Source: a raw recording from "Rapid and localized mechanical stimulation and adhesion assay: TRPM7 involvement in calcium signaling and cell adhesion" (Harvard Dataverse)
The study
The authors vibrate the gel beside human umbilical vein endothelial cells (HUVECs) with a glass probe and record intracellular calcium. One series varies the gel coating; the other compares TRPM7 siRNA (TRPM7 is an ion channel with a kinase domain) with non-targeting siRNA.

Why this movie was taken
It is one of many single-field recordings, belonging to the TRPM7 siRNA group, and was not selected for what it shows. siRNA was given 2 days earlier; the gel is fibronectin-coated 20 kPa polyacrylamide, at 37 C. Left: DIC. Right: same field, YPet/ECFP ratio of the Cameleon calcium FRET sensor (higher = more calcium), log colour scale: blue <=1.5, cyan 2.0, green 2.7, yellow 3.7, red >=5. Brightness follows sensor fluorescence; colour in dim areas is unreliable. 40x widefield; pixel size about 0.4 um (inferred). 21 unevenly spaced frames over 557 s: frames 1-7 every 30 s (0-180 s), frames 8-13 about 6 s apart (285-317 s), then every 30 s. The stimulus falls in the gap between frames 7 and 8; vibration (about 207 Hz) is not filmed and the probe position is not logged. Ratio channels were smoothed and background-subtracted; no bleach or drift correction.

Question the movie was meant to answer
Does the calcium ratio differ before and after the stimulus in a TRPM7 siRNA-treated cell, and if so where, when and for how long?

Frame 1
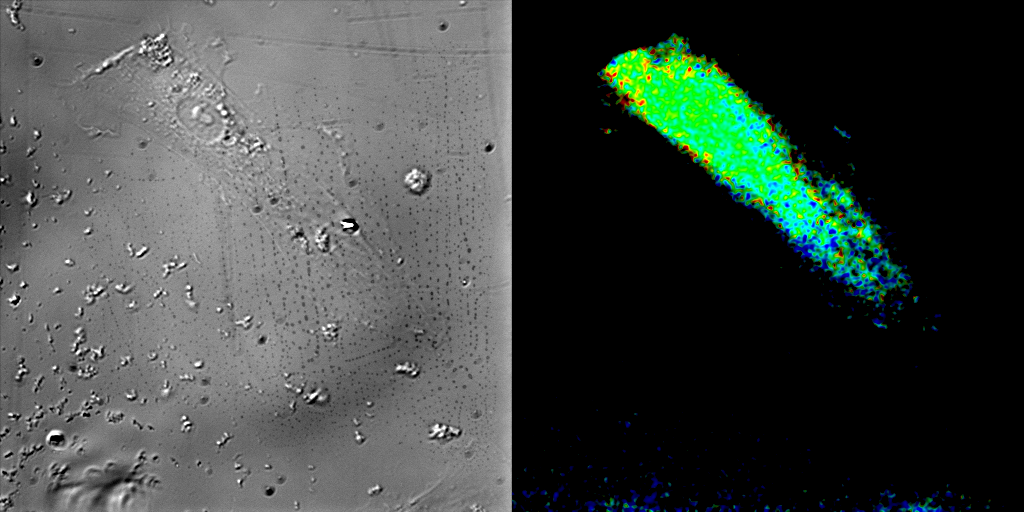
This HUVEC is sitting before stimulation with a smooth calcium ratio, and this frame is the first point of its baseline. An endothelial cell keeps cytosolic calcium low (typically around 100 nM in other work) by pumping it out across the plasma membrane and into the ER. Force passed from the matrix through integrins and actin can open membrane channels or trigger ER release, and the calcium that enters can adjust contractility, adhesion and nitric oxide production. When calcium binds Cameleon, the sensor folds, bringing ECFP and YPet together and raising the ratio. The experiment will shake the fibronectin gel and ask whether this response survives with less TRPM7, a calcium- and magnesium-permeable channel; the frame cannot show how complete the knockdown is.

The sensor-filled part of the cell is elongated, with the nucleus in the broad end and a dim tail, and thin folds outside it suggest a flat lamella too thin to read. A second cell shows only as a dim edge at the field's border, with no obvious contact. The ratio is about 2.5 to 3 around the nucleus and falls to about 2 in the tail. Dimness alone does not make that slope, because equally dim margins at the nuclear end read near 3; it could be a real calcium gradient or an uneven field background. The extreme values speckled along the margins are probably noise, not local calcium sparks. One frame cannot tell whether this baseline is steady.

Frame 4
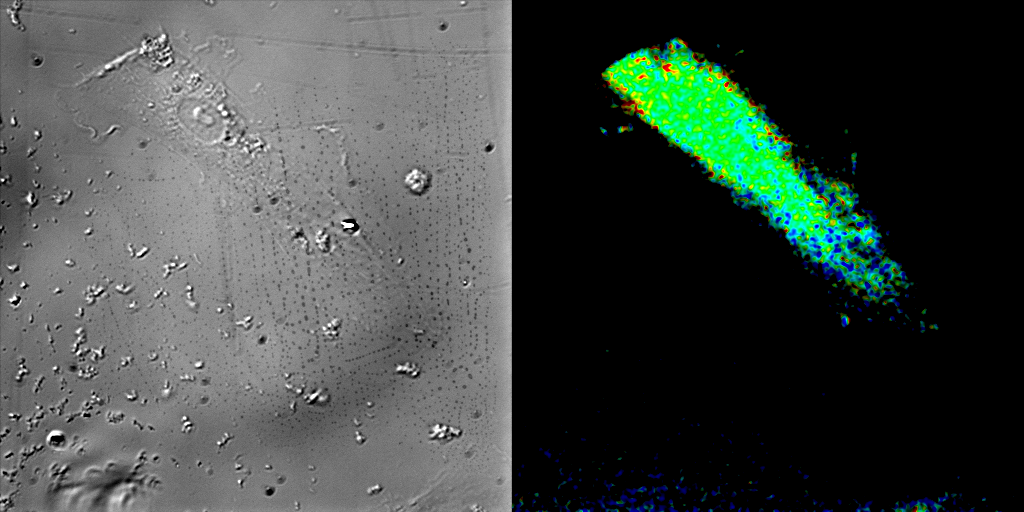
The cell is holding its calcium steady at rest: the ratio around the nucleus stays near 2.5 to 3 and still falls off toward the tail, with no wave or sustained rise over these 90 s (by the log). Leak into the cytosol is presumably balanced by plasma membrane and ER pumps. Mid-body stays within a few percent, and the hot spots at the margins change without spreading, which supports noise. With a frame every 30 s, a transient lasting a few seconds could be missed.

The cell edge is not resting, though. Thin membrane folds on both flanks change shape and sharpen, probably ruffles driven by Rac and Arp2/3 actin assembly, without a detectable change in bulk calcium. Faint sensor signal coincides with these folds, which are probably thicker than the sheet around them. A thin lamella therefore probably extends beyond the elongated, sensor-bright part of the cell, and calcium there cannot be read.

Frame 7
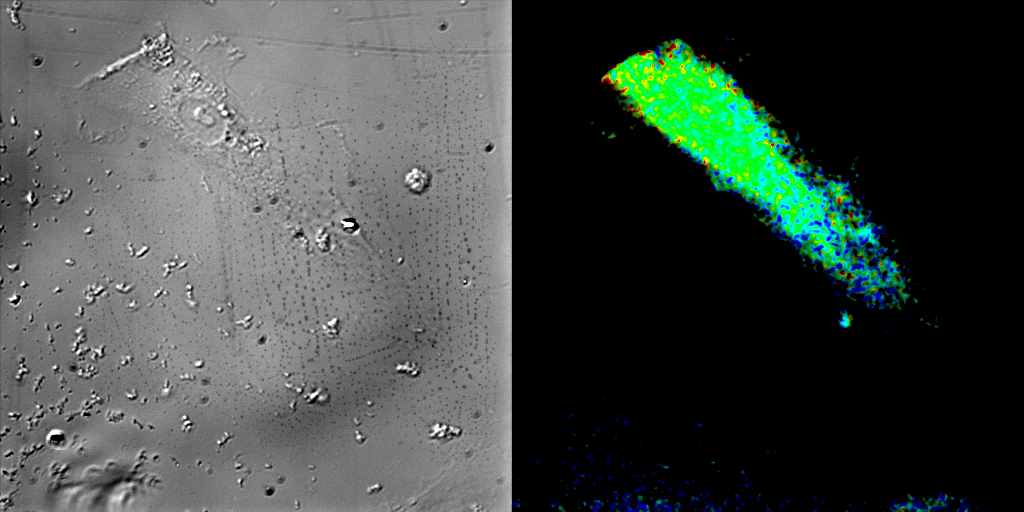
The cell keeps its calcium set point right up to the stimulus, and this is the last frame before vibration (180 s by the log). The ratio around the nucleus is still about 2.5, the slope toward the tail persists, and small changes along mid-body stay within flicker. A later sustained change can therefore be judged against a steady three-minute baseline, although brief transients between frames could have been missed. It says nothing about what TRPM7 contributes at rest, because there is no control cell here.

The cell is nevertheless moving. The sensor-filled nuclear end has drawn back toward the tail by roughly 2 to 3 um over these three minutes, so a slow retraction is under way before any vibration, probably as adhesions there release under actomyosin tension. The lamella also remains active: the left fold breaks up and becomes fainter while the straight ridge at the nuclear end persists. The faint sensor signal along the left fold almost disappears as the fold fades, supporting thickness as its source. The ruffle is probably flattening as its actin turns over, with no accompanying change in bulk calcium.

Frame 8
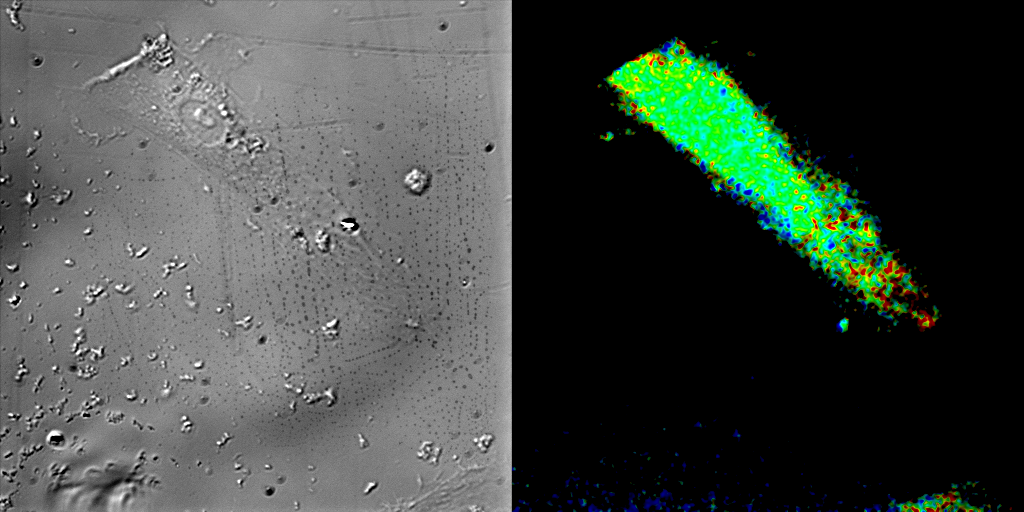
The distal half of the cell has raised its calcium while the nuclear half has not, a local response in the first frame after the vibration. By the log this is 285 s, 105 s after the last baseline frame. The ratio in the far tail rises from about 2 to about 3.4, in the middle of the tail to about 2.75 and at the tail's base to about 2.5, while the nuclear region stays at 2.45. A grading along the cell fits calcium entering near the tail. It is not a background shift acting on dim areas, because equally dim margins at the nuclear end do not change and even the brightest tail areas rise by about half.

The place makes mechanical sense. Debris just beyond the tail tip, roughly 20 to 45 um away and lying between the two cells, has disappeared or broken up during the gap, while debris elsewhere mostly sits still, so the probe probably worked near the tail. The second cell's edge also rises, from about 1.65 to 2.6, and its fringe becomes wrinkled, as if both cells nearest the disturbance responded.

In earlier work with a similar device, most untreated HUVECs answered with a whole-cell rise and about a fifth only locally, and blocking stretch-activated channels, phospholipase C or ER stores made local responses the majority (PMC3203865). Entry here may therefore have failed to recruit ER release. Residual TRPM7 or another stretch-activated channel could carry it. The onset is unseen, so an earlier, larger phase cannot be excluded.

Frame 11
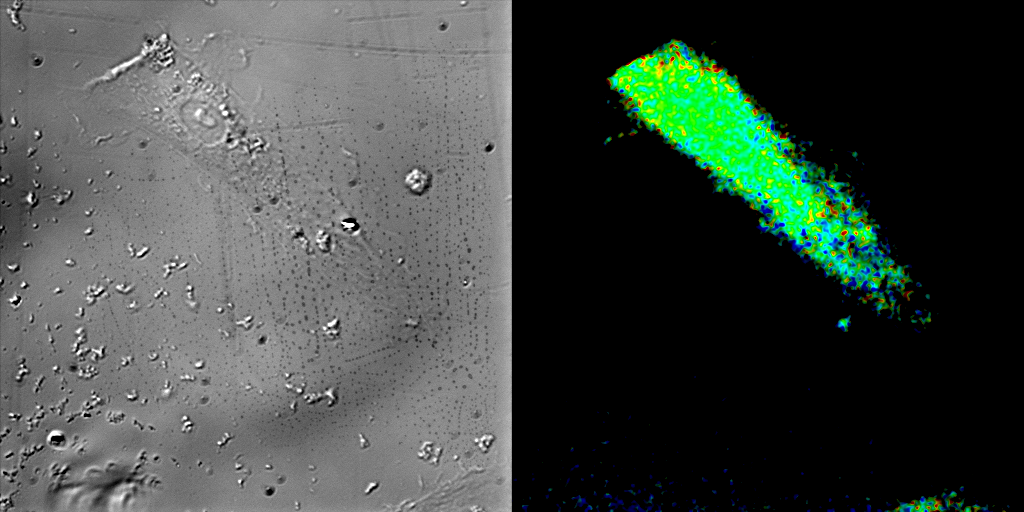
The cell is clearing the local calcium rise in its tail, while the nuclear region holds near 2.5 throughout. By the log this interval covers about 18 s (285 to 303 s). The far tail stays near 3.3 at 291 s, drops to about 2.4 within the next 6 s, and is about 2.3 at 303 s, still slightly above its baseline of about 1.9. At 291 s the rise also reaches a little farther in, with mid-body up about 10 percent, but it stops some 30 um short of the nucleus and fades there too. So calcium spread inward weakly without igniting a regenerative wave.

Pumps in the plasma membrane and ER, with diffusion into the larger body, could clear a thin process this quickly once entry stops. The second cell does not fall in step: its edge still reads about 2.4 at 303 s, against about 1.65 before the stimulus. Two cells recovering at different rates argue against a common drift in background and for separate calcium responses to one local disturbance. How much of either depends on TRPM7 cannot be read from this cell alone.

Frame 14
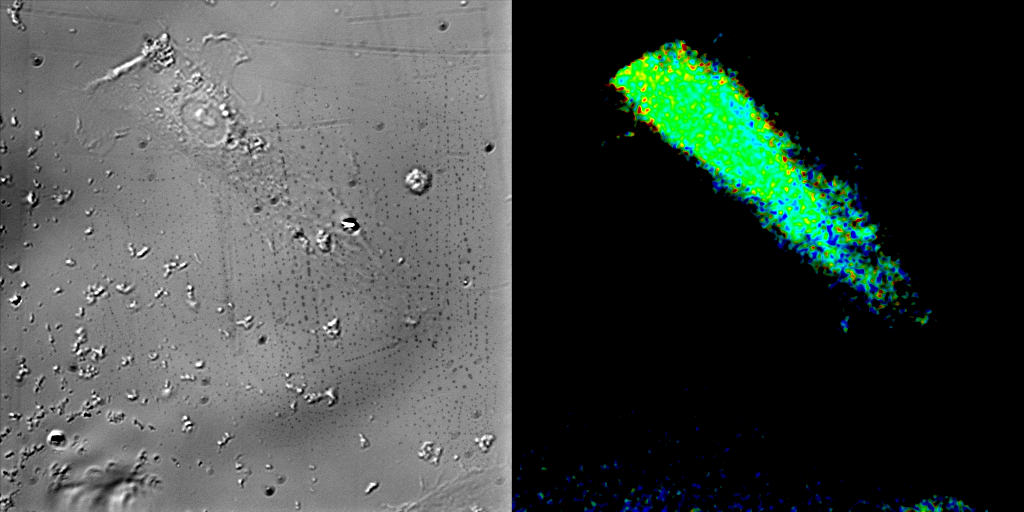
The cell completes its recovery and holds calcium at the pre-stimulus set point, with no delayed rise, wave or oscillation. By the log this interval is about 44 s (303 to 347 s). The tail is back near its baseline of about 2 by 310 to 317 s, some 25 to 30 s after imaging resumed, and the ratio around the nucleus stays near 2.5. The second cell recovers more slowly: its edge reads about 2.1 at 310 s and 1.85 at 347 s, still above its starting 1.65, which suits a stronger or longer entry, or slower pumping, in that cell.

Membrane activity continues. The fold beside the nuclear end becomes a sharper, curved edge and the left fold reshapes, probably through renewed actin-driven ruffling, with bulk calcium flat. The sensor streak beside the left fold shrinks to specks instead of growing, so fold thickness alone may not explain that signal.

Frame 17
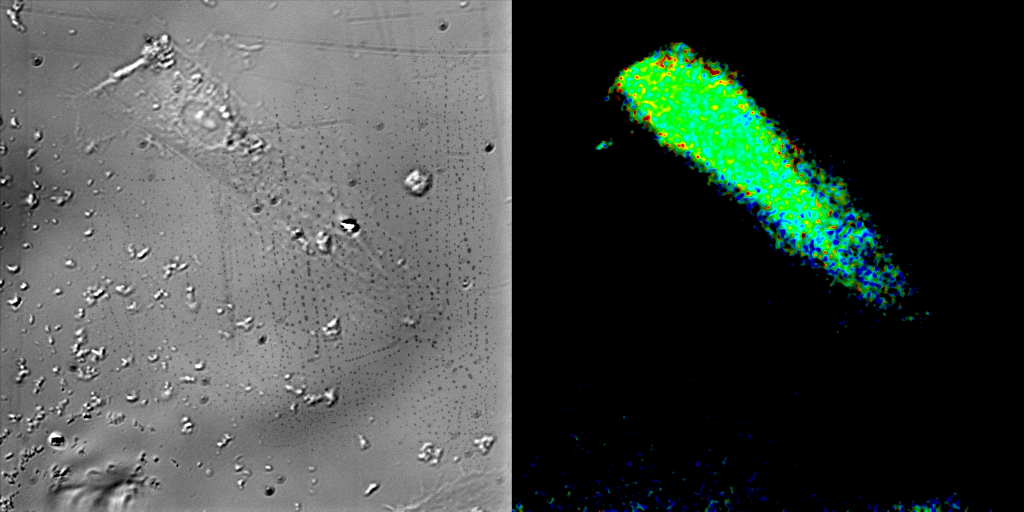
The cell is holding calcium at its resting set point, with no late wave or oscillation. By the log, this interval runs from 347 to 437 s, ending more than four minutes after the last baseline frame. The ratio stays near 2.5 around the nucleus and about 2 in the tail, and the high patches near the dim nuclear rim are no more common than at baseline, so they are noise. The second cell's edge reaches its starting value of about 1.6 by 377 s, while its fringe stays visibly reshaped. A thicker or displaced edge therefore does not by itself keep the ratio up, which supports calcium as the cause of the earlier rise.

The first cell keeps changing shape. Its nuclear end draws back by roughly another 1 to 2 um, while the left fold moves outward and a second fold forms beside it along the flank, probably through continuing actin assembly. The curved fold beside the nuclear end flattens into an irregular ridge. A sensor fleck follows the left fold and becomes more compact, which restores some support for local thickness as its source; its ratio is too unstable in this dim area to indicate a calcium change.

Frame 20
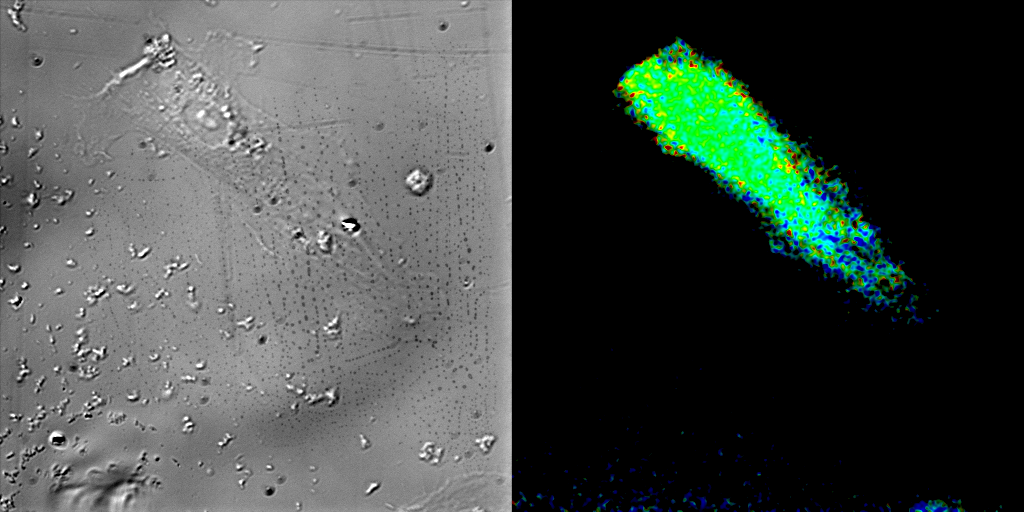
The cell is still holding calcium at its resting set point, and the log puts this frame at 527 s, nearly six minutes after the last baseline frame. Around the nucleus the ratio remains near 2.5, mid-body is at its baseline, and the tail stays near 2 apart from a small flicker to about 2.2 at 497 s. High patches at the nuclear rim come and go at the baseline level, which supports noise.

The lamella is still being rebuilt: the fold beside the nuclear end reshapes, while the left fold becomes fainter and more spread out, probably as its actin turns over, and the nuclear end continues its slow retraction. The sensor fleck beside the left fold dwindles and disappears as the fold fades, again consistent with local thickness.

The late frames show that the brief tail response left no lasting calcium change and did not reach the nuclear region afterward. Without a non-targeting siRNA cell in this field, confinement to the tail cannot be attributed to TRPM7 loss.

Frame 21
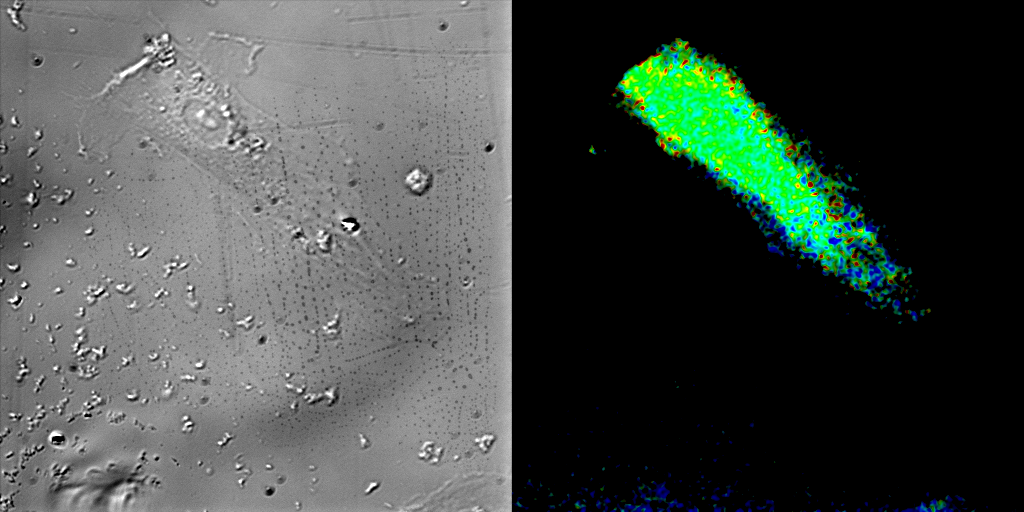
The cell ends the recording at its resting calcium set point, a little over six minutes after the last baseline frame. Cytosolic calcium around the nucleus still reads about 2.5, mid-body matches its baseline and the tail stays near 2. High specks scatter along one flank of the tail while low patches appear on the other, unlike the tail-wide rise at 285 s, so this is probably low-signal noise.

The lamella is the active part. Beside the nuclear end, the fold sharpens into a thin, angular ridge, and the left fold also tightens, probably as actin lifts or gathers the membrane. A sensor fleck reappears at the left fold as it sharpens, further support for local thickness.

The actin-driven edge thus stays active with no visible bulk calcium change, and the cell remains viable-looking. It did respond to the stimulus, but only briefly and only in its distal half as far as the film shows; what happened before imaging resumed, and whether normal TRPM7 would have carried the signal into the body, stay open.

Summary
This HUVEC keeps cytosolic calcium low by balancing leak with pumps, so force-opened channels or ER release should show as a higher Cameleon ratio. Throughout the baseline (0-180 s), the cell holds about 2.5 around the nucleus, somewhat higher at the nuclear end, and about 2 in the dim tail. At 285 s, the first frame after the gap, the nuclear half is unchanged but the distal half has risen in a graded way: about 3.4 in the far tail, 2.75 in mid-tail and 2.5 at the tail's base. The rise holds at 291 s, reaching weakly into mid-body, falls to about 2.4 in the far tail by 297 s and is gone by about 310-317 s. The cell then stays flat to 557 s.

The edge is active throughout, probably through actin turnover and adhesion change. Measured against stationary debris, the nuclear end draws back toward the tail by roughly 7 um over the movie, at about the same pace before and after the stimulus, while the left lamellar fold ends about as far outside its starting place. None of it accompanies a detectable calcium change in the nuclear region.

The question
Yes, there is a difference, and it is local and brief. Calcium rises in the distal half of the cell, for at most about 25 to 30 s after imaging resumes; around the nucleus there is no difference at any filmed time. A background shift is unlikely, because equally dim margins at the nuclear end do not change and bright tail areas rise too. Debris just beyond the tail tip vanished or broke up in the gap, so the probe probably worked there, although its position is not logged. The onset and any earlier phase before 285 s are unseen.

Earlier work with a similar device saw local responses in a fifth of untreated HUVECs and in most cells once stretch-activated channels, phospholipase C or ER stores were blocked (PMC3203865). In human mesenchymal stem cells, TRPM7 siRNA reduced force-induced calcium entry and abolished the oscillations fed by the ER (PMC4337650). A local rise that does not recruit the body fits that picture. Two non-targeting cells from the same dataset raised calcium over the whole cell for more than a minute. Three other TRPM7 siRNA cells showed almost nothing, a small patch on one flank, and a modest whole-cell rise on an already climbing baseline. That difference is suggestive only: the sample is small, knockdown in this cell is not measured, and probe placement varies.

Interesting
1. The second cell, at the field border, also rises, from about 1.65 to 2.6, and recovers more slowly, reaching baseline by about 377 s. Its fringe wrinkles across the gap and stays reshaped after the ratio has recovered, so a thicker edge alone does not explain the rise. Two cells flanking one disturbance probably responded separately, though a chemical signal such as released ATP could also link them. Confidence is moderate. Test with that cell centred, a logged probe position, apyrase and a calcium-insensitive sensor.

2. The rise stops some 30 um short of the nucleus. Either entry was too small to trigger ER release, or coupling to the ER was impaired by TRPM7 loss, or the tail is too far from the body's stores. Test by stimulating the tail and then the nuclear end of the same cell, with and without knockdown, and with an ER calcium sensor.

3. The nuclear end retracts while the left lamella advances, perhaps as the cell repolarises. Displacement is fairly certain, its cause is not. Because retraction starts before vibration and does not clearly speed up, stimulation need not drive it. Test with labelled actin and paxillin, traction maps, unstimulated cells, and Rac or ROCK inhibition. A sensor fleck that travels with the left fold probably marks cytosol thickened within it; a volume dye would tell.

